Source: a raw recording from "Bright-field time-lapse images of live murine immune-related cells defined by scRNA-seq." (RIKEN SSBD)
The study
Single live mouse cells were filmed in bright field, then isolated by an automated cell picker and profiled by single-cell RNA sequencing, which gave each cell its type. One set covers three cell lines (T cell, leukemia, hematopoietic progenitor); the other covers primary peripheral blood mononuclear cells (CD4+ T, CD8+ T and B cells).

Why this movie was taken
It is one of many recordings in a collection pairing label-free movies with sequencing-defined cell types, and was not chosen for any event. It shows one primary cell typed as CD8+ T. There is no fluorescent marker: grey levels are optical contrast and depend on focus. Nikon Ti2-E, 20x objective, one focal plane; 30 frames, 1 min apart, 0 to 29 min. The field is a 32 x 32 µm crop, enlarged 4x (bicubic) from 100 x 100 px, so 0.08 µm per pixel as shown but real sampling is 0.32 µm. Contrast is fixed; no frames were dropped or averaged. The crop appears re-centred on the cell in each frame (inferred), so travel cannot be read. No treatment or control is recorded; medium, temperature and substrate are unknown.

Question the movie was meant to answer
What do the outline, size and internal texture of a live cell of this type look like in bright field over about half an hour, and do they change?

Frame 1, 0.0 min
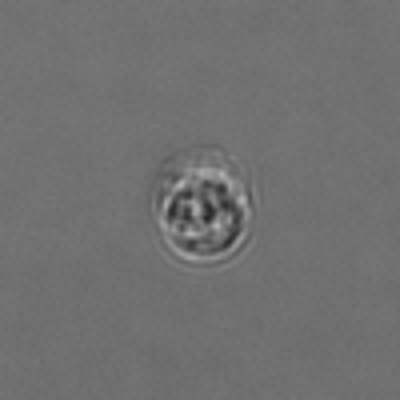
The movie follows one primary mouse CD8+ T cell, the lymphocyte that can mature into a killer of infected or tumour cells. In the circulating, unstimulated state such cells are typically small, with a thin shell of cytoplasm around a nucleus packed with condensed chromatin. Beneath the membrane, an actomyosin cortex sets the shape: even tension keeps the cell round, while local actin polymerisation or cortical weakening pushes out protrusions or blebs. The recording asks how steady that shape and interior are over half an hour; without a label, only differences in refractive index report on them.

The cell is now intact and slightly asymmetric. Its dense body, about 7 µm across, is probably mostly nucleus, and the coarse mottling inside would fit clumped heterochromatin with some overlying organelles, though focus also shapes this texture. On one side a smooth, pale cap extends roughly 2 µm beyond the dense body, making the whole cell nearly 10 µm long. The cap looks free of large organelles, so it is probably cytoplasm pushed to one side of an off-centre nucleus, either as a broad actin-driven protrusion or as a bleb. One frame cannot separate these, nor show whether the cell is polarised for crawling; how quickly the cap changes will help.

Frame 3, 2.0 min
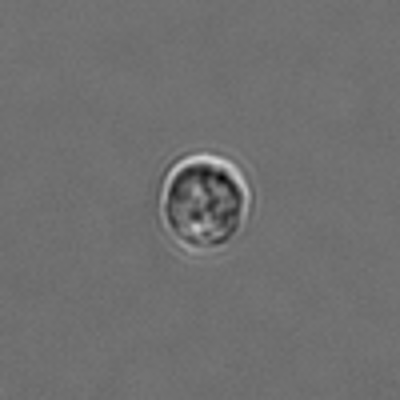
The T cell has lost its cytoplasmic cap from view and become more compact, which suggests that its cortex has pulled the cap back in. By 1 min the cap was reduced to a low crescent toward one flank. Now a continuous rim surrounds the dense body, and the cell has shortened from nearly 10 µm to about 8 µm, with a width near 7 µm. A slight corner on one flank keeps it from being perfectly round.

Loss within two minutes argues against a fixed cytoplasmic bulge. In other cells, blebs retract on this timescale as actin reassembles under the membrane and myosin II contracts it; a collapsing actin-driven protrusion could do the same, so the cap's origin remains open. The internal mottling has also rearranged. Chromatin probably did not reorganise that fast, so the cell may have rotated or shifted in focus; rolling could also have hidden the cap above or below the body.

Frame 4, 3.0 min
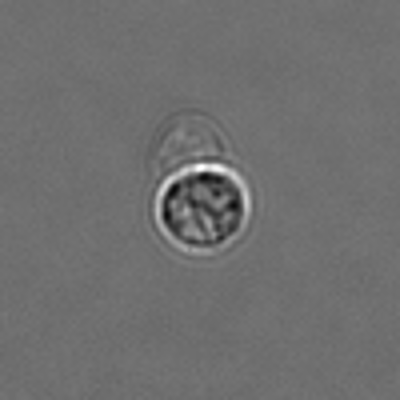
The T cell has pushed out, or brought into view, a broad dome within a minute, on the same flank that carried the first cap. The dome reaches about 4 µm beyond the body, twice as far as the cap, and is about 6 µm wide, while the body itself has become nearly round, about 7.5 µm across, and lost its corner. The cell therefore looks repeatedly dynamic rather than settled after one retraction, and the repeat on one side hints at a favoured site, such as a locally weak cortex or a patch of active actin.

The dome's low contrast suggests a thin sheet or dilute cytoplasm, largely excluding the nucleus and dense organelles, though faint texture shows it is not empty. A flat lamella driven by branched actin would fit, as would a large bleb inflated by cortical pressure; at least 4 µm per minute is feasible for either. In cultured killer T cells, lamellipodia are the usual protrusion, and the blebs that appear when Arp3 is depleted average only about 3 µm across [PMC7028084], so a dome this broad leans slightly toward a lamella. Membrane blistering from injury is also possible, but the body has not visibly swollen or lost its mottling. The mottling has rearranged again, so a focus shift or tilt may have helped reveal the dome. Whether it retracts, swells or leads movement should help separate these.

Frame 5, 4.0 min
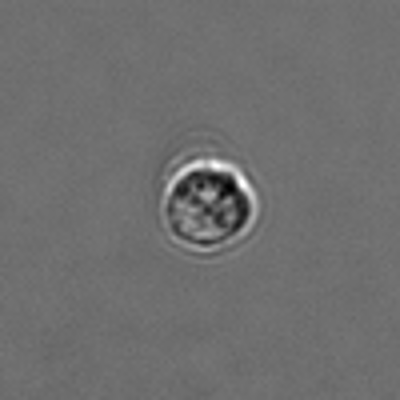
The T cell has withdrawn most of its dome within a minute, or turned it out of the focal plane. Only faint arcs remain on that side, reaching about 2 µm beyond the body instead of 4 µm, and the outermost may partly be diffraction fringes. Such quick reversal weakens the idea of a passive injury blister, which would more likely persist or swell. It fits actomyosin pulling back a bleb, or a thin lamella collapsing as its actin disassembles.

The body remains about 7.5 µm across, so the dome probably held little volume, as a thin sheet would. The body has also lost its roundness: one shoulder beside the former dome is flattened or slightly indented, leaving a blunt corner next to it. Uneven cortical contraction could produce this. The interior mottling keeps much of its arrangement over this minute, unlike the minutes before, so a large roll is unlikely and both the retraction and the indentation are probably real reshaping. Two excursions from the same flank in four minutes show a labile surface, but not yet a rhythm or directed crawling.

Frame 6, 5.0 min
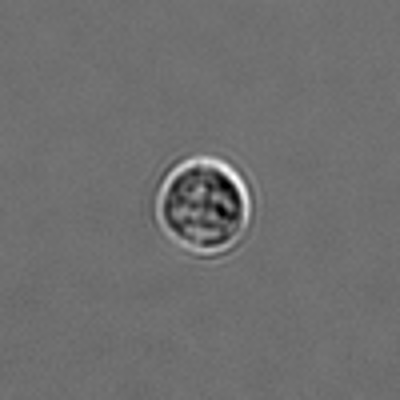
The T cell has finished clearing its dome and rounded up, as expected if cortical tension has evened out around the surface. The faint arcs beyond the body have gone except for narrow fringes that follow the outline. The flattened or indented flank has filled out into a smooth curve, leaving a slightly egg-shaped cell still about 7.5 µm across. The indentation was therefore a transient deformation, probably a local contraction that relaxed, with internal pressure pushing the membrane back out.

The interior again gives a useful check. A small dense spot beside a paler patch, a dense centre and a pale band near the opposite edge keep roughly the same arrangement, allowing for a slight turn or stretch, although their contrast has changed. A large roll during this minute is thus less likely, favouring real reshaping over a new viewing angle. The unchanged size and retained mottling give no sign of swelling or collapse. Whether this is rest or a pause before another protrusion remains open.

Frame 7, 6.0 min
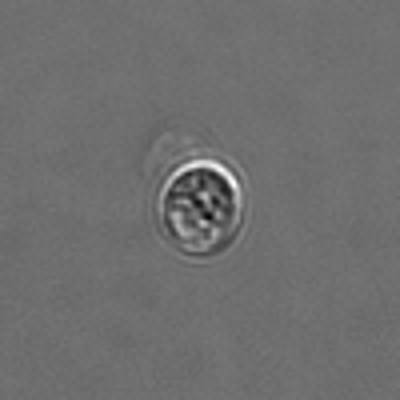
The T cell's rounded state was only a pause: within a minute it has extended another faint dome, reaching about 3 µm beyond the body, or brought it into focus. This third excursion in six minutes comes from the same flank as the first two, only slightly round the edge, so one region of the cortex probably keeps destabilising and recovering. A cell tumbling freely would be expected to show its domes on changing sides. Three events at one frame per minute still cannot establish a rhythm.

The dome has only faint, patchy edges and no bright refractile rim like the body's. That modestly favours a thin lamella spread by branched actin over a rounded, pressure-filled bleb, though a bleb out of focus could look similar.

The body is now more oval, about 6.5 by 8 µm, having narrowed by up to 1 µm. Cortical squeezing could do this, but the mottling has rearranged and the rim is lost on the side away from the dome, so the cell may have tilted or changed height. The rim is always weaker on that side for optical reasons, which makes its loss a poor guide. Some of the narrowing may therefore be optical. The body still shows no swelling.

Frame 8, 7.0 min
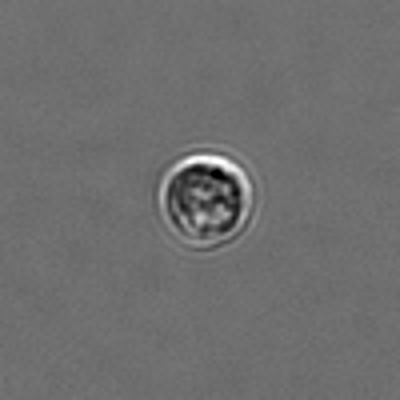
The T cell has taken back its third dome within a minute and rounded up again, so each excursion so far has been followed by recovery of a compact shape. No trace of the dome remains beyond the fringes that follow the outline, and the oval body is again nearly circular, about 7.5 µm across. The narrowing at 6 min was therefore reversible, with no sign of lasting volume loss. Actomyosin retraction followed by evening-out of cortical tension would explain both changes.

The domes at 0, 3 and 6 min hint at a cycle of roughly three minutes, but one-minute sampling and three events leave that tentative.

The refractile rim is now thick and continuous, as expected if the cell became taller and more spherical, although a focus change would do the same and could also hide a thin dome. A very dark spot under the rim might be a dense organelle, clumped chromatin or a cortical fold; its persistence would help decide.

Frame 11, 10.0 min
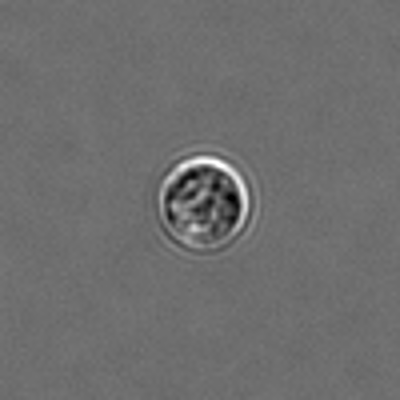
The T cell has stayed compact for three minutes, its longest spell without a visible dome so far, so its cortex now seems able to hold internal pressure more evenly. The roughly three-minute cycle suggested earlier predicted a dome near 9 min. Instead, the cell only became slightly egg-shaped, about 7 by 8 µm, with a brief blur in the rim on the shoulder beside the former domes, and by 10 min was nearly round again. Irregular protrusion now fits better than a regular oscillation, though a thin dome out of focus could be missed.

The interior rearranges between frames even while the outline holds. That separates texture from protrusion: another CD8+ cell in this collection that stayed round throughout also changed its mottling every minute. Rolling of a weakly attached cell, turning of the nucleus inside it, organelle movement or focus shifts could each do this. The very dark spot does not hold its place; similar spots appear elsewhere under the rim at 8 and 10 min, so it cannot be treated as one tracked organelle. The steady size and retained mottling show no sign of swelling or breakdown.

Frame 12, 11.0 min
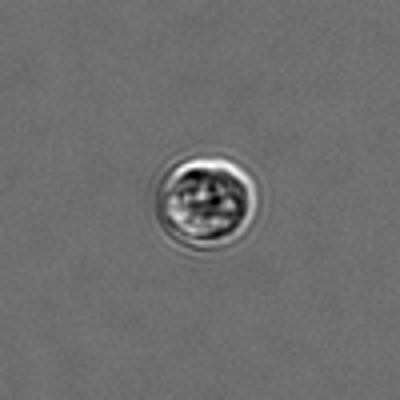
The T cell's quiet spell is giving way to mild uneven deformation, probably because cortical tension is no longer balanced around the surface. The nearly round outline has become a broad oval, about 7 by 8 µm, with its long axis roughly across the direction in which the cell was slightly longer a minute ago. A shallow notch lies at the edge of the flank the domes came from, with a flattened stretch and a blunt corner beside it. A local actomyosin contraction would pull the membrane in there while internal pressure pushed the cell wider elsewhere, as probably happened on the neighbouring shoulder at 4 min.

On the opposite side, where the rim is always weaker for optical reasons, it has faded further and a narrow crescent seems to separate the dense interior from the outer edge. This might be a low swell of cytoplasm, but tilt or focus could also explain it, especially as the mottling has rearranged again. No dome has emerged, so whether this deformation precedes a protrusion or simply relaxes remains open.

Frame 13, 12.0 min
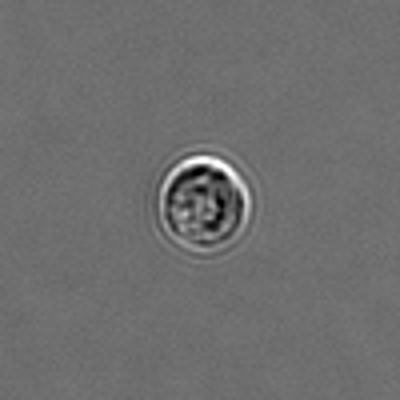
The T cell has relaxed its deformation without visibly extending a fourth dome, so uneven cortical tension does not always lead to a large protrusion. The shallow notch has filled out, and the broad oval has become a nearly round, slightly egg-shaped cell, about 7.3 by 7.8 µm, with its long axis now roughly across the previous one. One flattened stretch ending in a blunt corner remains, so the cortex has probably not evened out completely.

The refractile rim is continuous again, and the narrow crescent where it had faded is gone. That crescent could have been a low swell drawn back in, but a return from tilt or defocus fits equally well.

Beside the corner, a dark curved band now lies about 1 µm inside the rim, with paler material outside it. It might mark the edge of an off-centre nucleus bordered by cytoplasm, although the rearranged mottling means that rotation or focus could have created this view.

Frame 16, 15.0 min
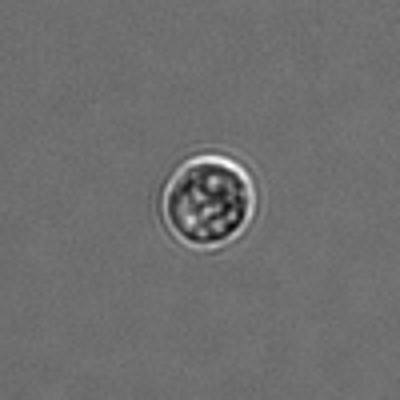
The T cell deforms locally once more and then rounds up without extending a visible dome, so its cortex still fluctuates but now recovers before a large protrusion forms. At 13 min the flattened flank sharpened into a small notch beside a blunt corner, on the shoulder that was indented at 4 min. By 14 min the corner had softened, leaving a faint break in the rim, and the cell had shortened across that flank from nearly 8 to about 7 µm. Now the outline is smooth and about 7.3 by 7.6 µm. A brief actomyosin contraction that relaxed under internal pressure would fit, although a small membrane fold could also make the notch. Its return to one shoulder suggests a patch of cortex that is more contractile or more weakly anchored.

The dark curved band was gone by 13 min, which weakens its reading as a stable nuclear edge. Several small pale spots look similarly placed at 14 and 15 min, but the interior as a whole is no more alike than in frames many minutes apart, so a roll is not excluded. The spots may be vesicles, lipid droplets or gaps between dense chromatin; focus affects their brightness. Lasting swelling or breakdown is still absent.

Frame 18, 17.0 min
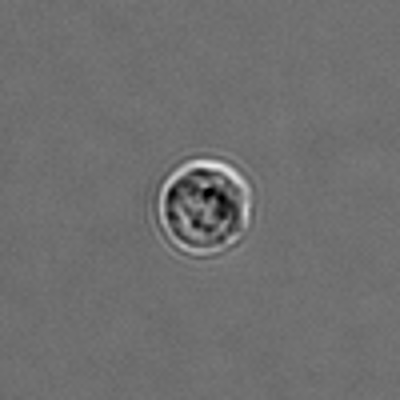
The T cell holds its round shape for another minute, then deforms along one flank, so the recovery at 15 min was again temporary. It is smooth and nearly circular at 16 min. By 17 min a stretch about 3 µm long has straightened, with a blunt corner at one end and a small step, where the rim breaks, at the other. The corner end lies on the shoulder that was notched at 13 min, so the unevenness has probably returned to the same region and spread along it. Overall size stays near 7.3 by 7.6 µm, so any volume change is too small to see.

A patch of cortex contracting more strongly could flatten this flank. The greyer strip between the dense interior and the straightened edge could instead be cytoplasm gathering in a low swell where the membrane-cortex link has weakened. A fold or tilt is also possible, and no dome has emerged.

The pale spots seen at 14 and 15 min are unrecognisable by 16 min, and the dark patches rearrange again by 17 min. The spots therefore cannot be treated as stable organelles; rotation or a focus shift probably contributes.

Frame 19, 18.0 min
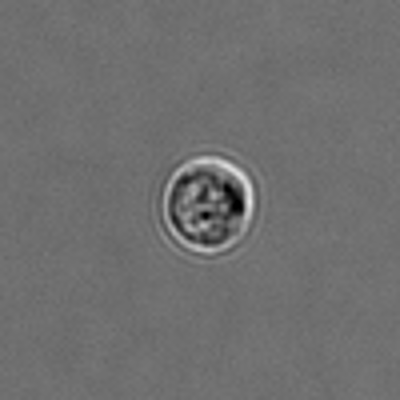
The T cell has closed the small step in its outline and bowed its straightened flank outward again, so this deformation also relaxed within a minute without leading to a visible dome. The rim is continuous, leaving a slightly longer oval of about 7.1 by 7.8 µm with a mild flattening at one shoulder. A local contraction that eased while internal pressure pushed the cortex back out would fit; such a transient step is unlikely to have been a lasting membrane fold.

Very dark material, about 2 µm long, now lies against the recovered flank where the greyer strip had been, with a paler area remaining beside it. The nucleus or dense organelles may have shifted toward the cortex, displacing cytoplasm sideways. However, the rest of the mottling has rearranged too, so rotation or a focus change could equally have brought this dense region into view. The nearly unchanged size still gives no sign of swelling.

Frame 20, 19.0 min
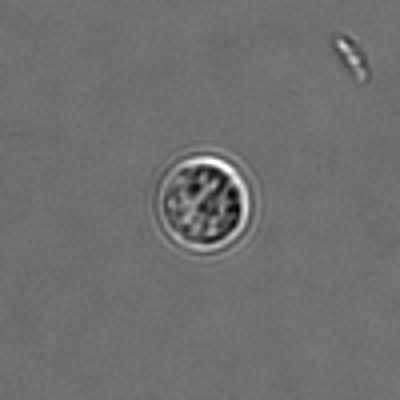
The T cell has rounded up further, probably as cortical tension evened out after the last flank deformation. The mild shoulder flattening is gone, leaving a smooth, nearly circular outline of about 7.2 by 7.6 µm with no visible dome. The small decrease in length is too slight to show volume loss.

Mottled material now reaches the rim almost everywhere, and the paler area beside the recovered flank is no longer distinct. Displaced cytoplasm may have spread back around the nucleus. The 2 µm dark mass has given way to smaller patches along the same flank, and a pale band now crosses the interior, so it was probably not one solid body. The uneven rim brightness leaves tilt, rotation or focus as alternatives.

A segmented rod about 4 µm long has also entered the crop, more than 10 µm from the cell. It could be a bacterium, perhaps a dividing pair, or debris. Without contact, nothing links it to the cell's rounding.

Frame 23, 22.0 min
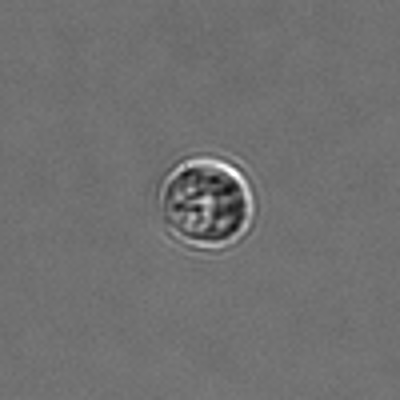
The T cell is still cycling between local deformation and recovery. At 20 min a shallow dent marked the same shoulder that was notched at 13 min, with very dark material just beneath it. By 21 min the dent had filled out, leaving a smooth oval of about 7.2 by 7.9 µm with a continuous rim. Local contraction followed by relaxation would fit, in a patch of cortex that keeps being disturbed.

At 22 min the cell is shorter again, about 7.4 by 7.2 µm, and the unevenness is on roughly the opposite flank: the rim is interrupted for about 2 µm, with a straightened edge below the gap. The rim is always weaker on that side for optical reasons, so the gap alone proves little, though it is deeper than usual. A low swell may be starting where the membrane-cortex link has weakened, but a small fold or tilt could also break the rim. No dome extends there yet, and the mottled interior shows no sign of spilling out.

The mottling rearranges each minute, so rotation or focus still contributes. The rod left the view by 20 min while deformation continued, giving no support for its involvement.

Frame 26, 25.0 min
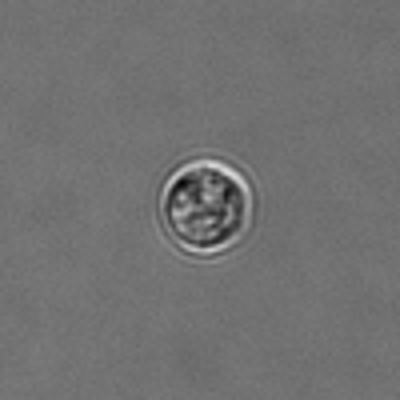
The T cell has again restored its outline without extending a dome, and the uneven stretch of cortex is back on the side that was straightened at 17 min. The rim gap at 22 min had closed by 23 min, leaving a smooth oval of about 7.2 by 7.7 µm, so it was not the start of a large protrusion. At 24 min a blunt corner with a tiny rim break appeared roughly opposite the old gap, while the rim faded on the far side, where it is always weaker for optical reasons. By 25 min that rim was continuous again, and the edge beside the corner had straightened for about 2 to 3 µm.

Notches and corners have therefore kept returning to one side of the cell, next to where the early domes emerged. A patch of cortex that stays more contractile or more weakly anchored would fit, although the brighter rim there also makes small dents easier to see. The mottling rearranges every minute all the same, so focus shifts, movement inside the cell or partial rolling are likely. With no dome visible since 6 min and the size steady near 7.3 by 7.6 µm, the cell now mainly makes small, reversible deformations and shows no sign of swelling.

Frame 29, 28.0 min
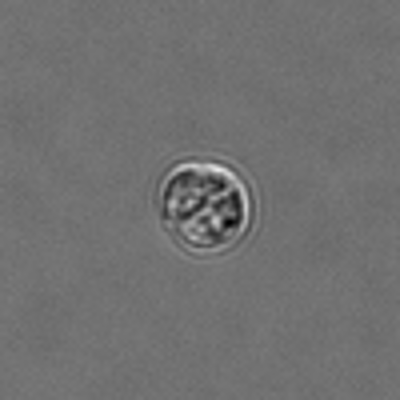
The T cell made one more small deformation and largely reversed it, this time with the dense interior and the outer edge seeming to separate briefly. By 26 min the straightened edge had bowed out again, while the rim broke on roughly the opposite flank, where it is always weaker for optical reasons. At 27 min a greyer crescent, about 1 µm wide, lay on that flank between a pale inner border and the cell's edge. Cytoplasm may have gathered there as the nucleus sat off-centre, or a low bleb may have formed where the membrane-cortex link weakened; tilt or defocus could also produce such a double edge, as may have happened on the same side at 11 min.

By 28 min the crescent was gone, leaving a small step on the same flank and a shallow dent close to where the early domes had emerged. Local cortical contraction could have driven the cytoplasm back, with the step as a remnant or fold. The cell is about 7.1 by 7.4 µm, too little change to show volume loss. The mottling still rearranges every minute, so rotation cannot be excluded, and no large dome has returned.

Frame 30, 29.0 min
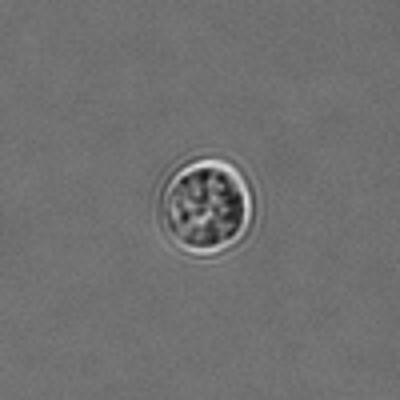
The T cell ends the recording by restoring a closed outline once more, probably as cortical tension evened out and internal pressure pushed the membrane back out. The small step and the shallow dent seen at 28 min have both filled out, so neither was a lasting fold. The rim now follows the whole edge, though it stays weak on its usual dim side, leaving a slightly egg-shaped cell of about 7.0 by 7.5 µm with one mildly straightened flank. The mottling has rearranged without becoming clearly finer or coarser.

Over the half hour, the cell went from large, quickly reversed excursions, last seen at 6 min, to small dents and rim breaks that mostly recovered within a minute or two. Settling after handling or weaker attachment might explain this, but neither is recorded. The cell neither swelled nor visibly broke down. It kept no stable front, yet its activity was not evenly spread: all three excursions left from one flank, and the clearest dents fell mostly on the shoulder and side next to it, which suggests a region of cortex that stayed more active or weaker. Its size was therefore steadier than its outline, and its internal texture was the least reliable feature.

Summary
A lymphocyte's shape reflects a balance between internal pressure and its actomyosin cortex: even tension keeps the cell round, while local actin growth, contraction or weakening deforms it. This CD8+ T cell passed through two phases. Early on, it showed broad, pale excursions, all from the same flank: a cap of about 2 µm at 0 min, a dome of about 4 µm at 3 min and one of about 3 µm at 6 min. Each was lost or nearly lost within one to two minutes, probably by actomyosin retraction, leaving a compact cell at 2, 5 and 7 min. Their low contrast and breadth suggest thin lamellae or dilute cytoplasm, but blebs remain possible.

From 7 min, no large dome was visible. The cell instead made shallow dents, corners and rim breaks, as at 11, 13, 17, 20, 22, 24 and 27 min, and mostly recovered within a minute or two. The clearest dents lay on the shoulder and side next to the dome flank. Rim breaks on the opposite side, as at 22 and 26 min, are weaker evidence, because the rim is dimmer there in every frame, as in two other cells from the same plate. The cell neither swelled nor visibly broke down, and held no lasting front.

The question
The movie answers partly. The outline is a smooth, nearly round or slightly egg-shaped body with a bright refractile rim, seen at 5, 12, 19 and 29 min. It does change, strongly at 0, 3 and 6 min and mildly afterwards. Body size stays mostly near 7 to 8 µm; the final 7.0 by 7.5 µm is too close to the sampling limit to show shrinkage. The interior is coarsely mottled, probably clumped chromatin with organelles. Its pattern is usually no more alike between successive minutes than between distant ones; the clear exception is 3 to 5 min. One focal plane cannot say whether rotation, internal movement or focus causes this. Three other CD8+ cells in the collection differ: one from the same plate stayed round without large domes, and two from another plate kept changing shape and protruding to the end. This cell lies between them, so no single outline is typical of the type.

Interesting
1. Large excursions gave way to small deformations after 6 min. The cell may have settled after handling, lost adhesion or stiffened its cortex. I am confident in the visible shift, because the dome flank stays at background contrast from 7 min, though domes outside focus could be missed. I am unsure of the cause; a CD4+ cell on the same plate kept reshaping to the end, so settling was not general. Labelled actin and membrane filmed every few seconds would separate lamellae from blebs; myosin inhibition and controlled adhesion would test the cause.

2. Excursions and the clearest dents favoured one side of the cell while the texture kept rearranging. A lasting weak or active patch of cortex would explain the first, and a nucleus or organelles moving inside a cell that does not tumble freely would explain both. I am moderately confident in the one-sidedness, though dents are easier to see where the rim is bright. Partial rolling remains possible. Fast z-stacks with nuclear and centrosome labels would decide, as would tracking in uncropped fields.

3. A segmented rod about 4 µm long appeared at 19 min and was gone by 20 min. It could be a bacterium, which would matter for the culture and sequencing, or debris. My confidence is low. Culture, DNA staining or a search for bacterial reads would test it.

